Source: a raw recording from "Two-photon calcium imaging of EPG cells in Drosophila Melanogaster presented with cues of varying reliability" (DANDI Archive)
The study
The authors ask how cue reliability shapes the head-direction signal of EPG (compass) neurons in Drosophila, and how cues are combined and learned. Head-fixed flies walk on an air-supported ball with a bright stripe and/or wind as direction cues.

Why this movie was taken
One of many recordings in the collection, not chosen for what it shows. Adult female, fly 37, 60D05/GCaMP7f; the stripe is the only cue, in closed loop (it moves with the fly's own turns), after a block pairing stripe and wind. GCaMP7f brightens with calcium, a proxy for activity. EPG axons tile the protocerebral bridge, a row of glomeruli running across the frame; each half maps the full circle of directions. Top: two-photon fluorescence, mean of 12 planes, so depth is lost. Bottom: same view, rise above each pixel's 20th percentile in the clip, smoothed; leftover brain movement also shows. 183 frames over 0-59.51 s, about 0.33 s apart, each averaging 3 volumes; rigid in-plane motion correction, no bleaching correction. The view is rotated 90 degrees and may be mirrored; scale not recorded. Ball heading, sampled every 1.5 s, went back and forth between about -53 and +94 degrees relative to 0 s, without a full turn. The excerpt had the most turning of three random stretches.

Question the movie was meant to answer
Where in the protercerebral bridge is EPG activity, and does its position or strength change as the fly turns with the stripe as its only cue?

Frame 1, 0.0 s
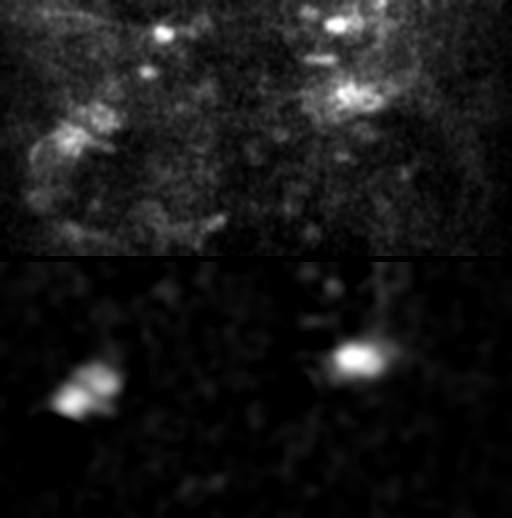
The EPG neurons are holding a compass signal: a compact calcium peak in each half of the protocerebral bridge, with most glomeruli between and beside them near baseline. Each EPG neuron has dendrites in one wedge of the ring-shaped ellipsoid body and sends its axon to one bridge glomerulus. Other work shows that local excitation and broad inhibition, the latter relayed largely by Δ7 neurons in the bridge, sustain one bump of activity on the ring. Because each bridge half maps the full circle, that single bump should appear twice, as here.

In one half, GCaMP7f is raised in two neighbouring glomeruli separated by a dim cleft; in the other, a stronger, broader peak probably also spans adjacent glomeruli. The small spots above the bridge are bright in raw fluorescence but barely above their own baseline, so they are probably cell bodies or neurites with steady signal rather than part of the bump.

As the fly turns, self-motion input should push both peaks the same way along the bridge, while ring neurons carrying the stripe's position anchor them. The experiment asks whether the stripe alone, after its pairing with wind, keeps the bump strong and tied to heading. One frame cannot show that coupling yet.

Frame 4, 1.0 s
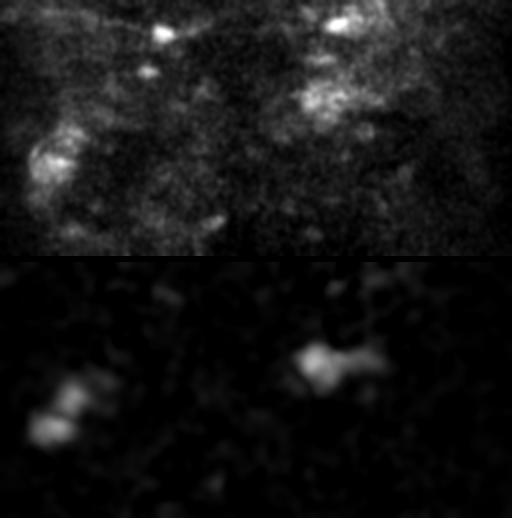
The compass bump is moving: within a second, EPG activity has shifted by about one glomerulus the same way along both bridge halves, away from the midline in one half and toward it in the other. That matched direction is what a single bump rotating around the ellipsoid body should produce, and it supports the two-copies reading. Stationary bright spots nearby argue against brain motion.

The activity is handed on between neighbours. In one half, the inner glomerulus fades, its neighbour stays active and the next one out is recruited. In the other, activity rises on the midline side while the original site dims, leaving a tail that may partly be slow GCaMP7f and calcium decay.

The fly is turning: its recorded heading goes from 0 to 33 degrees in the first 1.5 s, close to what a shift of one glomerulus should represent. PEN neurons of one bridge side probably drive EPG neurons ahead of the bump, though stripe input could also pull it. Both peaks are weaker now, perhaps because activity is spread across glomeruli mid-shift.

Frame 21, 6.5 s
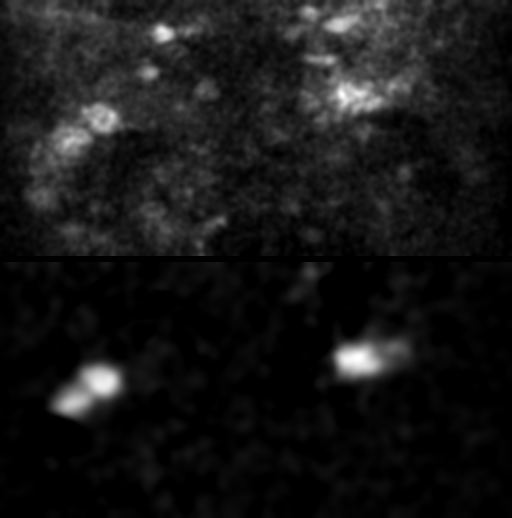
The compass bump drifted about one more glomerulus in its original direction, faded to under half its usual strength, then swept back and returned strongly. By about 4 s, activity had passed to the outermost glomerulus in one half and to the midline-side one in the other. By 5.6 s both peaks looked almost gone above baseline, but raw fluorescence shows a dim bump persisting outward in the first half and over the inner two glomeruli of the second; these sites are often active, so the subtraction hides it. At 5.9-6.2 s the intermediate glomeruli lit up in both halves, and by 6.5 s the bump was strong again near its 0 s position, so it swept back through its neighbours rather than jumping.

The fly's recorded heading stayed at 33-34 degrees from 1.5 to 4.5 s, so it was probably hardly turning while the bump drifted and faded, and it had turned back to 1 degree by 6.0 s, with PEN input probably raising and moving the bump. In other work, faster walking accompanies a stronger EPG bump [PMC5440168]. The neighbouring bright spots persisted but dimmed by a quarter to a third, so a small depth shift may contribute to the fading.

The dimming deepened as activity narrowed, so my suggestion that spreading across glomeruli weakened the peaks looks wrong.

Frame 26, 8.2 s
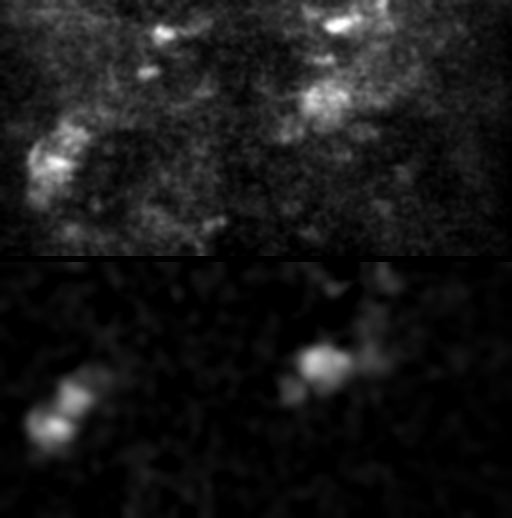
The compass bump held its place for about a second, then rotated by roughly one glomerulus in its original direction, back toward where it had drifted before fading. Until 7.2 s the EPG peaks were strong and nearly still. At 7.5 s the outer member of the active pair in one half had caught up with the inner one; by 8.2 s the inner had nearly gone silent and the next glomerulus outward was active. The other half shifted toward the midline in step, with a fainter glomerulus further inward joining. At 7.8 s old and new sites were active together, so here too the bump swept through neighbours rather than jumping.

The hold fits the fly's recorded heading, 1 degree at 6.0 s and -7 at 7.5 s. A turn relayed by PEN neurons probably drove the shift that followed, though no heading sample falls within it. Both peaks dimmed as they moved, which weakens my idea that turning made the bump strong at 6.5 s. Brief, shared activity in each glomerulus may blunt the peaks, or EPG axons entering these glomeruli may carry less GCaMP7f.

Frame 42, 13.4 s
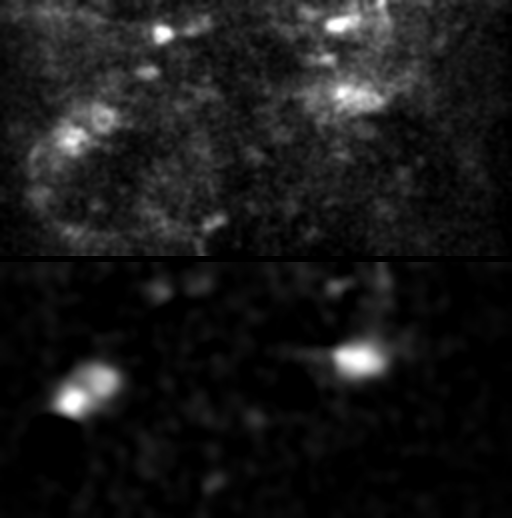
The compass bump is now swinging back and forth over one to two glomeruli rather than drifting one way. The EPG peaks stepped back by 9.2 s, advanced into the outer glomeruli by 10.8 s, retreated by 11.8 s, advanced again by 12.4 s, then returned by 13.4 s. The other half kept step throughout, moving toward the midline whenever the first moved outward, so this is one bump reversing.

The swings follow the fly's alternating turns: recorded heading is -12 degrees at 9.0 s, 36 at 10.5 s and 21 at 12.0 s, with outward bump positions at the higher headings. PEN neurons of opposite bridge sides probably push the bump in turn. The fly may be correcting around a preferred stripe direction.

Strength again follows position: peaks are strongest at the backward end (9.2, 13.4 s) and weaker outward. Part of this may be the baseline subtraction: the outer glomerulus drops below its own reference when the bump leaves, suggesting that it is active so often that its rise is understated.

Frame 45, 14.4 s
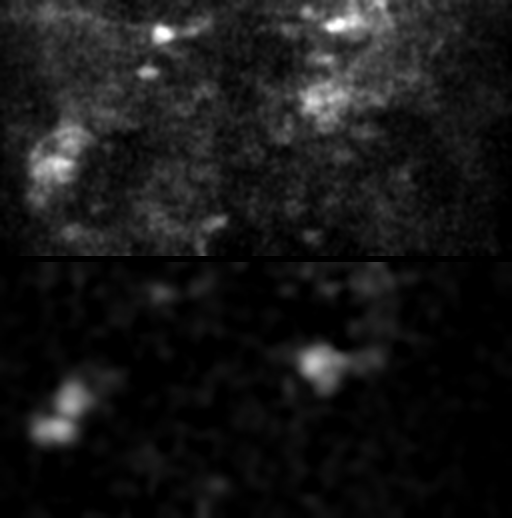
The compass bump is rotating again in its original direction, by about one glomerulus in a second, and it passes smoothly between neighbours rather than jumping. In one half, the inner EPG glomerulus fades first, its neighbour stays active throughout, and the next one out is clearly recruited by 14.4 s. In the other half, activity spreads toward the midline at 13.7 s, is shared about evenly at 14.1 s, then leaves only a weak tail at the old site. Part of that tail may be calcium and GCaMP7f decay.

At roughly 45 degrees per second, this suits an ordinary turn, with PEN neurons probably exciting EPG neurons ahead of the bump while inhibition silences those behind.

The outer glomerulus brightens in raw fluorescence before its computed rise appears, supporting the idea that its activity is understated and making its apparent lag behind the other half doubtful. The raw peaks dim too, however, so baseline subtraction cannot explain all the weakening.

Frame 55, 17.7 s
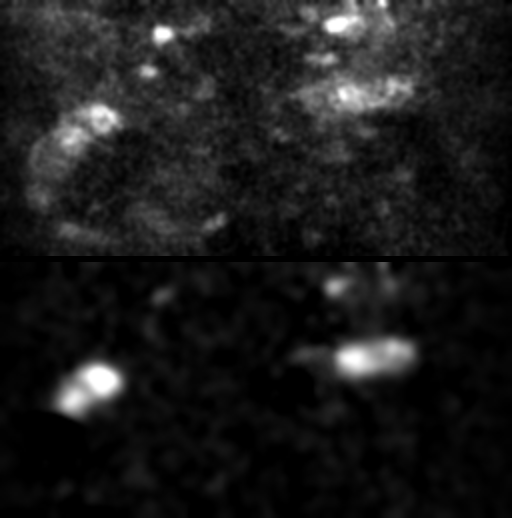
The compass bump finished its outward rotation, held there for about a second, then swung back by roughly two glomeruli. From 15.0 to 16.0 s, dim EPG activity stayed mostly in the outer glomerulus of one half, while the other half's peak sat nearer the midline. By 16.7 s the next glomerulus inward was active almost alone, and by 17.7 s its inner neighbour had become strongest. The other half moved away from the midline in step, so the bump swept back through its neighbours.

The fly reversed its turn, its recorded heading falling from 28 degrees at 15.0 s to -2 at 16.5 s. PEN neurons probably relayed that turn to the bump, while Δ7-relayed inhibition may have helped silence the outer glomerulus.

The intermediate glomerulus is much brighter at 16.7 s than during the outward pass at 14.4 s, so position alone cannot set bump strength, as I had implied; turn vigour or direction, or how narrowly activity is concentrated, may also matter.

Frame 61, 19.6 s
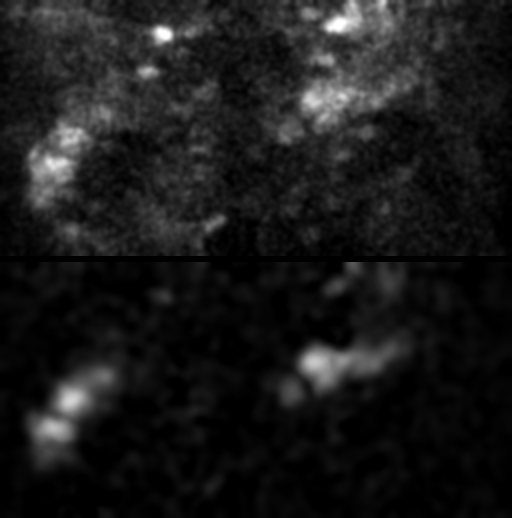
The compass bump reached the end of its backward swing, crept forward, then turned quickly outward again. At 18.0 s EPG activity was concentrated in the inner glomerulus of one half and strongest at the far lateral end of the other. By 18.6 s the outward neighbour was regaining activity, while the other half's peak had shifted one step toward the midline, where it stayed until 19.0 s. The neighbour then took the lead at 19.3 s, and by 19.6 s the next glomerulus outward had joined; the other half moved toward the midline in step, with a faint separate glomerulus active beyond its main peak.

The extreme position matches an extreme heading: the fly's recorded heading is -53 degrees at 18.0 s and 31 at 19.5 s. It probably began that turn slowly and then sped up, with PEN neurons pushing the bump. Activity now spans about three glomeruli with lower peaks, probably because a fast bump is averaged within each frame and slow GCaMP7f decay leaves a trail. That partly restores spreading as a cause of dimming, which I had dismissed, at least during fast shifts.

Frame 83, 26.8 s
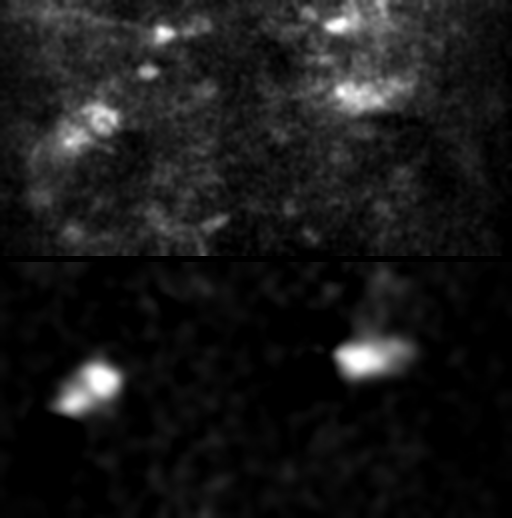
The compass bump moved to the outward end of its range, made a quick swing back and out again, paused, then swung back and strengthened sharply. By 20.9 s the EPG trail had cleared and the outer glomerulus led; by 21.9 s the next one out had joined, as had a midline-side neighbour in the other half. At 22.2-22.9 s the bump stepped back by about one and a half glomeruli, leaving one glomerulus of the first half active almost alone, and it was outward again by 23.5 s. It then sat nearly still until about 25.5 s. By 26.8 s the peak lay about two glomeruli inward, and the other half had shifted laterally in step.

The fly's recorded heading shows the same swing: 25 degrees at 21.0 s, -2 at 22.5 s, 26 at 24.0 s and 15 at 25.5 s. PEN neurons probably drove each shift. Fast movement cannot explain the dim pause from 23.5 to 25.5 s, so behavioural state, location or understated rises probably contribute.

Small spots above the second half rose while the bump was mostly outward and faded at 26.8 s. I earlier called such spots steady, but some may be neurites of the active EPG neurons; slight depth movement is an alternative.

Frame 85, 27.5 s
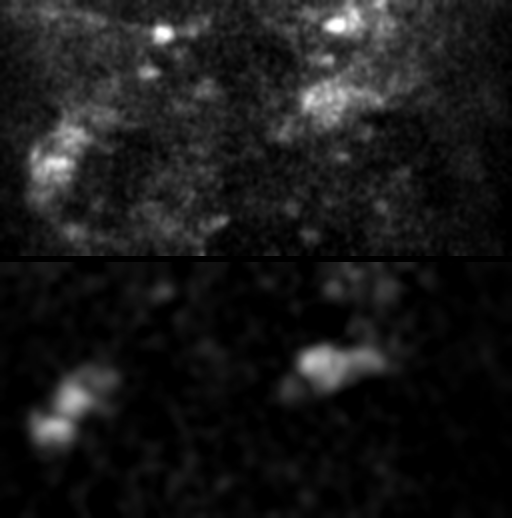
The compass bump stayed only briefly at the backward end before turning outward again, advancing by roughly one to one and a half glomeruli in 0.7 s. At 27.1 s, EPG activity in one half passed its lead from the inner glomerulus to the neighbour; by 27.5 s the inner one was only a weak tail and the next glomerulus out was strongly active. In the other half, a midline-side glomerulus appeared at 27.1 s and led by 27.5 s, with a fainter one further inward joining.

The fly probably reversed into a brisk turn, with PEN neurons driving the handover; its recorded heading of -2 degrees at 27.0 s fits a backward bump beginning to turn outward, but no sample gives the turn's speed. Each half now spans about three glomeruli with lower peaks, again linking dimming to fast movement and residual GCaMP7f signal.

The first half's outer glomerulus brightens in raw fluorescence at 27.1 s without a computed rise, so its apparent lag is again largely a baseline effect. Faint spots above the second half return with the outward move, weakly favouring active neurites.

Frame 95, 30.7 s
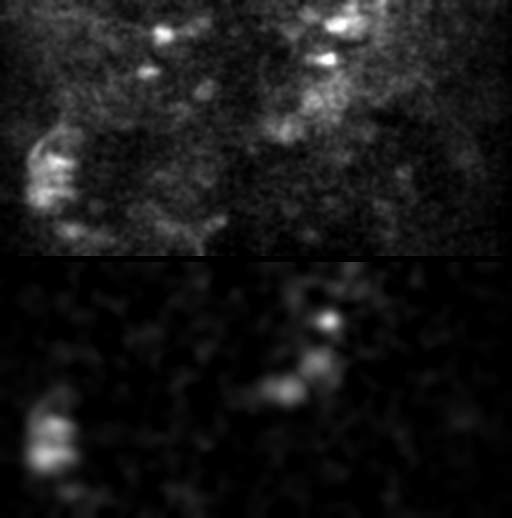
The compass bump finishes its quick outward turn, then creeps further instead of swinging back. By 28.1 s the trailing EPG glomerulus of the first half has largely faded, leaving its outer neighbour in the lead. The next one out then rises gradually over about 2.5 s and takes a slight lead at 30.7 s. The other half shifts toward the midline in step, and its inner glomerulus finally edges ahead. The creep matches the fly's slow turn the same way, with recorded heading going from 29 degrees at 28.5 s to 41 at 30.0 s. Weak PEN drive probably lets two neighbouring glomeruli share the bump.

The first half stays bright while the second dims, so bump strength alone cannot explain this dimming. GCaMP7f loading, axon depth or baseline probably contributes.

One spot above the second half brightens steadily in raw fluorescence as the midline-side glomerulus gains, while other spots there fade. This selectivity favours a neurite of those EPG neurons, though local depth movement remains possible.

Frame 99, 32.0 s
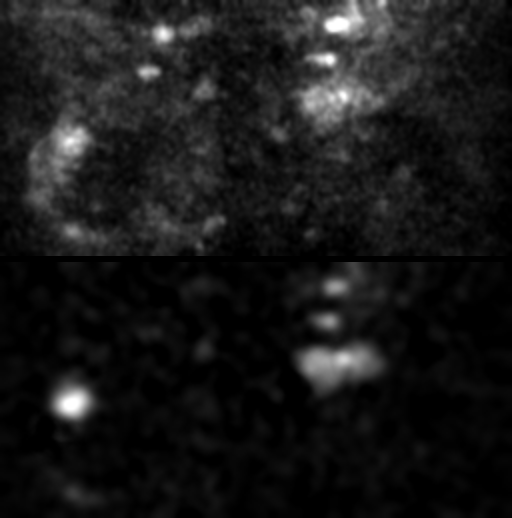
The compass bump reverses and rotates back by about two glomeruli in one second. It first sharpens at the outward end: at 31.1 s the outer EPG glomerulus of the first half dominates, and in the second half only the midline-side one is active. By 31.4 s three neighbouring glomeruli share activity in the first half, the inner one leads at 31.7 s, and by 32.0 s it is active almost alone. The second half shifts laterally in step, ending across two glomeruli.

The fly turned the opposite way, its recorded heading falling from 41 degrees at 30.0 s to 4 at 31.5 s. PEN neurons probably pulled the bump through its neighbours while inhibition cleared the trail. The peak is lowest while spread and strong at both ends, supporting motion blur. The bright outer peak at 31.1 s shows that the outward end is not inherently weak, as I had suggested.

Above the second half, one spot fades as another rises, consistent with neurites of different EPG neurons.

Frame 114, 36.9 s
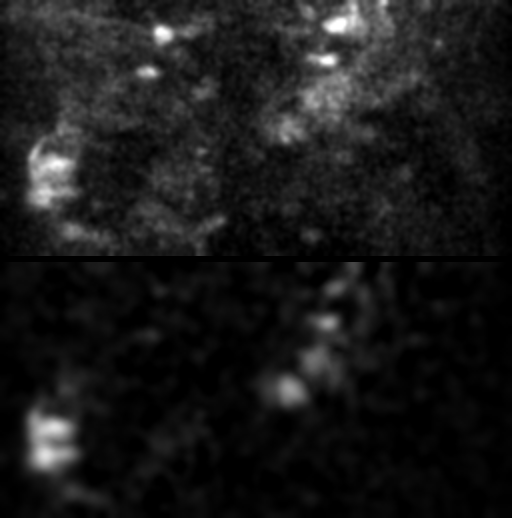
The compass bump swings outward and back twice, then turns outward a third time, each leg taking about a second or less apart from one pause. In the first half, the EPG peak leaves the inner glomerulus by 32.7 s, returns by 33.7 s, goes out again by 34.7 s, pauses at 35.3 s and snaps back at 36.0 s, with a faint trace one glomerulus further in. By 36.9 s the next two glomeruli outward share it almost equally. The second half keeps step, moving laterally with each return and toward the midline with each outward swing.

The fly is probably alternating left and right turns, with PEN neurons of opposite sides taking over in turn. Its recorded heading, 21 degrees at 33.0 s, 30 at 34.5 s and 12 at 36.0 s, agrees with the bump at each sample: highest when the bump is outward, lowest as it snaps back. The bump is therefore tracking heading, although samples 1.5 s apart miss some of these quick swings.

The peaks are strongest in both halves at the backward end, and dim during the 34.7-35.3 s pause, so motion blur cannot explain all the dimming. At 36.9 s only the second half is weak, again suggesting local differences in GCaMP7f signal or baseline.

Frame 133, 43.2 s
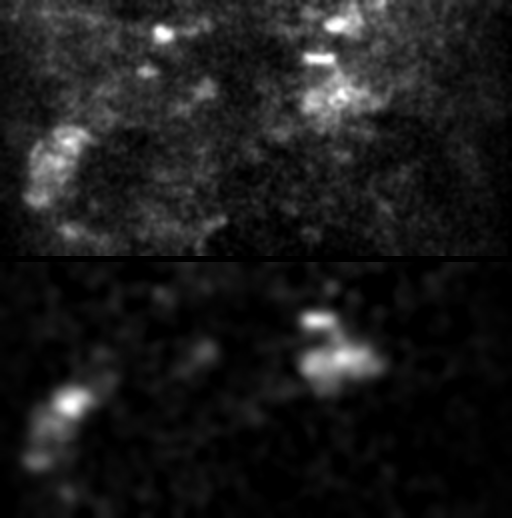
The compass bump makes two small swings, parks at the outward end, then turns back sharply. In the first half, EPG activity steps inward at 37.9 s, outward at 38.9 s, inward again at 39.9 s, and from 40.5 to 42.5 s is led by the outermost glomerulus, active almost alone by 41.2 s. By 43.2 s the lead has moved about two glomeruli inward, with weaker activity left behind. The second half matches each step, ending broad and lateral.

The fly probably wavered, then turned toward the outward end: its recorded heading rises from 23 degrees at 39.0 s to 70 at 40.5 s. Heading then eases to 50 at 42.0 s while the peak stays in the same glomerulus, so the bump was steadier than the fly. The sharp return is probably a reversed turn under PEN drive. The strong, narrow hold suits local excitation with inhibition silencing neighbours, and shows that a resting bump need not be dim.

The lower spot over the second half, which brightened during the hold, stays bright after the bump leaves. That weakens my reading of it as a neurite of the midline-side EPG neurons, though slow GCaMP7f decay could contribute.

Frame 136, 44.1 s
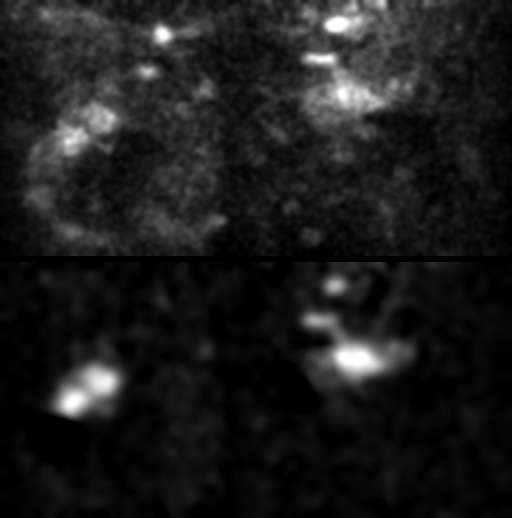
The compass bump keeps rotating backward but more slowly, with a brief hesitation, moving roughly half to one glomerulus in a second. In the first half, the outer EPG trail clears by 43.5 s as the next glomerulus inward joins the leader. That newcomer weakens at 43.8 s, then nearly matches the leader by 44.1 s. The second half keeps step: its peak concentrates laterally, regains its midline side at 43.8 s, then shifts laterally again with a faint extension beyond. This matched wobble suggests that the single bump itself paused or slipped back slightly.

The backward position agrees with the fly's recorded heading, -22 degrees at 43.5 s. It probably slowed its turn, then resumed it, with PEN drive weakening and recovering, but heading is sampled too sparsely to show the wobble. Both peaks are strong although two glomeruli share activity, so sharing alone does not weaken the bump.

Above the second half, the lower spot dims at 44.1 s as the upper one brightens, partly restoring the neurite reading I had weakened, with a lag from the bump's departure.

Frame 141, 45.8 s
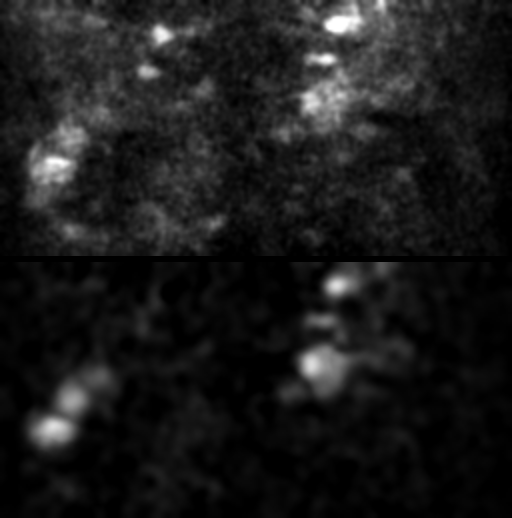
The compass bump completes its backward swing, holds for about a third of a second, then rotates outward by roughly two glomeruli in a second. At 44.5 and 44.8 s the inner EPG glomerulus of the first half dominates, while two lateral glomeruli share a very strong peak in the second. By 45.1 s activity is spreading outward; the next glomerulus leads at 45.4 s and the one beyond it by 45.8 s, leaving a fading trail. The second half moves toward the midline in step, with a faint site further inward joining.

The fly reversed its turn, its recorded heading reaching 5 degrees at 45.0 s after -22 at 43.5 s; the bump's far backward position between those samples suggests that it first turned a little further back. The opposite set of PEN neurons probably took over. The peaks are again strongest at the backward hold and drop during the sweep, which fits motion blur plus a positional difference.

The upper spot over the second half dims while the bump is lateral and brightens as the midline-side glomerulus is recruited, strengthening the reading that it is a neurite of those EPG neurons.

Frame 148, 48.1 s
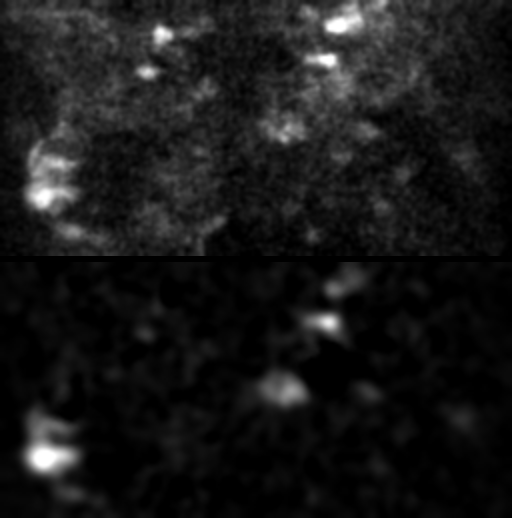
The compass bump overshoots outward, slips back, then rotates to the outward end of its range and sharpens there. In the first half, EPG activity spreads into the outermost glomerulus by 46.4 s, retreats about one glomerulus by 47.1-47.4 s, then shifts outward quickly. The outermost glomerulus leads at 47.7 s and dominates by 48.1 s. The second half matches each step, ending with only its midline-side glomerulus active.

The fly turned strongly outward, its recorded heading rising from 29 degrees at 46.5 s to 94 at 48.0 s, the furthest in this recording, and probably made a brief counter-turn on the way. PEN neurons probably drove the handover while inhibition cleared the trail. The strong outermost peak again argues against an inherently weak outward end. The second half's vacated glomerulus drops below its own baseline, so its rises are probably understated too.

Above the second half, the lower spot rises and falls with the midline-side glomerulus, while the upper one fades as its neighbour empties. This refines my last reading: the upper spot probably belongs to the intermediate glomerulus's EPG neurons, the lower to those nearer the midline.

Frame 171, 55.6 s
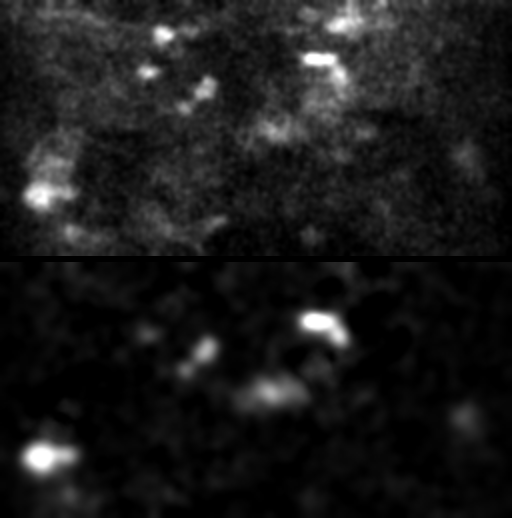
The compass bump stays near the outward end of its range for over seven seconds, with three brief slips of less than a glomerulus. In the first half, EPG activity is concentrated in the outermost glomerulus by 48.4 s, is shared with its inner neighbour at about 51.5, 53.2 and 54.4 s, and concentrates outward again between slips and by 55.3 s. The second half matches this: the intermediate glomerulus rejoins each time and then fades, while the midline-side peak extends inward at both extremes.

The fly's recorded heading falls from 94 degrees at 48.0 s to 68 at 49.5 s, then stays at 45-50 from 51.0 to 54.0 s, when the slips occur. The steadier stretch suits weak PEN drive nudging a bump kept in place by recurrent excitation and stripe input. At 55.5 s heading is already 31 degrees while the bump is still fully outward, so the neural signal may lag a turn. A faint far-lateral site appears at 50.0-51.0 s and 55.3-55.6 s, perhaps the circular map beginning to wrap around.

The lower spot over the second half stays very bright, and another between the halves brightens and persists, despite the slips. My tight assignment of the lower spot to midline-side EPG neurons now looks doubtful; slow depth drift could contribute.

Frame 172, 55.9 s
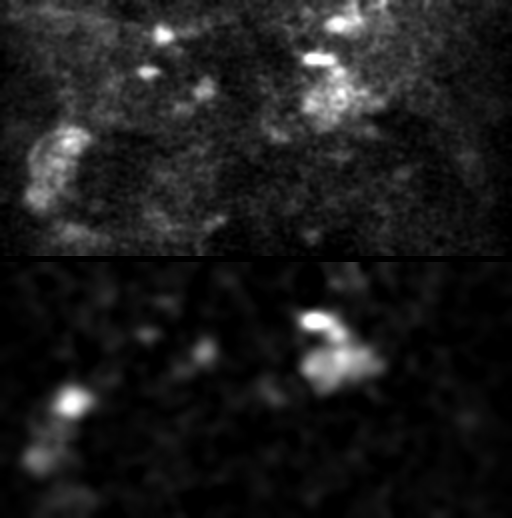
The compass bump breaks out of its long outward hold and rotates backward in one frame interval. In the first half, the outermost EPG glomerulus drops to a weak remnant, while a glomerulus about two positions inward takes the lead. In the second half, the midline-side glomerulus nearly empties as the intermediate one and its lateral neighbour become active.

The lead moves faster than in earlier swings. The fly's recorded heading had fallen to 31 degrees by 55.5 s, from 45 at 54.0 s, so the direction fits a turn back under PEN drive, but the change is modest; either a quick turn falls between samples or the bump is catching up with heading. In the first half, the glomerulus between old and new peaks is bright in raw fluorescence but barely rises above its baseline. That fits a fast sweep averaged within the frame, with residual GCaMP7f signal behind it, but a jump cannot be excluded.

The faint far-lateral site fades as the bump leaves, supporting the wrap-around reading. The spot between the halves also dims, which favours a neurite of the midline-side EPG neurons over slow depth drift, while the lower spot over the second half still stays bright.

